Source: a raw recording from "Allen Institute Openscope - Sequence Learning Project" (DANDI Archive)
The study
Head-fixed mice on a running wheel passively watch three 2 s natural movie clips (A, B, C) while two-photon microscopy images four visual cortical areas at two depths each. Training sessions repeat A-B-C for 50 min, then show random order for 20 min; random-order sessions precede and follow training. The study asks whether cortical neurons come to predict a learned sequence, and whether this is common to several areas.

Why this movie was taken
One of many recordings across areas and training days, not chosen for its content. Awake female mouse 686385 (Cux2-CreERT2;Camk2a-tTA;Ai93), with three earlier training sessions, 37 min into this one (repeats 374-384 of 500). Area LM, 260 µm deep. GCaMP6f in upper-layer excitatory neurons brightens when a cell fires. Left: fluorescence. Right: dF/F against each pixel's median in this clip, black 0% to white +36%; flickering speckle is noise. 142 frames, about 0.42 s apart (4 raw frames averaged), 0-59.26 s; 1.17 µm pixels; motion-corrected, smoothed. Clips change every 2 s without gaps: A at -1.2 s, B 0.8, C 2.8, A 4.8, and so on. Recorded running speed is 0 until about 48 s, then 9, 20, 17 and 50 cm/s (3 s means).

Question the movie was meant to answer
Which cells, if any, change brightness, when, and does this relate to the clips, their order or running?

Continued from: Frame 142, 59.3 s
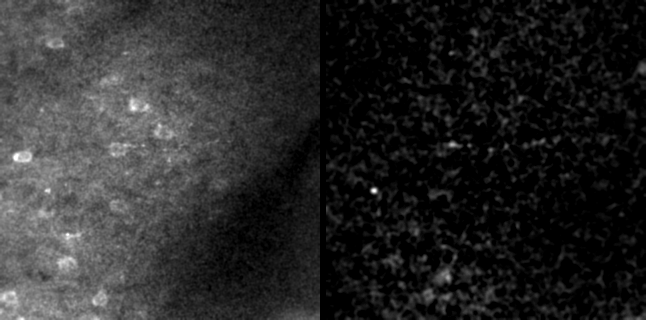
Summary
LM upper-layer excitatory neurons combine visual input, local inhibition and behavioural state. When they spike, calcium enters and GCaMP6f brightens, then fades as calcium is cleared. Here firing was sparse and brief: usually a few somata were active, while most resting rings barely changed. Stronger bursts also lit neurites, probably dendrites invaded by spikes.

While the mouse sat still, part of this activity kept time with the clips. A round neuron fired 0.4-0.8 s into five successive C clips (3.4, 9.2, 15.6, 21.4, 27.3 s), and often in B. A lower-field neuron fired 0.3-0.7 s into most A clips from 17.2 s on (strongest at 35.3 s). Its neighbour fired in five successive B clips from 26 s, with variable size and timing. The neuropil rose by 1-3% about 0.8 s into most B clips.

As running began, the corner cell fired (48.3 s, then 49.6-52 s) and the neuropil rose by nearly 7% at 50.4 s, then faded while speed increased.

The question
Yes for the clips, with limits. Of 37 active spots at rest, 13 repeated at a fixed point of the 6 s cycle; at other cycle lengths none to two did. The neuropil rise in B was present in all eight resting repeats, weakly in some. Cells were less reliable: the round neuron lapsed after 27.3 s, the A neuron missed 41.2 s, and the B neuron was silent at first.

Order cannot be tested here, because A-B-C never changes. In a random-order recording of the same mouse three days earlier, the neuropil still rose in all five B clips, and a soma at the matching position rose in seven of nine A clips and not on grey. Clip content can therefore explain these responses without the trained order.

Running came with a widespread neuropil rise, but quiet somata rose no more than their surroundings. There was one bout, with some movement (51.3-51.7 s).

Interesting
The neuropil followed B even when individual somata failed. It may report input shared by many axons and dendrites; in V1, neuropil is known to respond more reliably than nearby somata (PMC5519560). I am fairly sure of the timing, which also appears in recordings of two other mice, less of the source. Axon-targeted GCaMP would test this.

The neuropil and the corner cell rose soon after running began, yet faded at the highest speed. They may follow the onset of running or arousal rather than speed. Confidence is low: one bout, partly coinciding with clip B. Averaging many running onsets, with pupil tracking and a static screen, would test this.

Several strong responders were nearly invisible at rest (7.6, 53.4 s), while many bright rings stayed quiet, so selecting cells by resting brightness would bias results. I am moderately sure; a static red marker would reveal silent cells and track depth shifts.

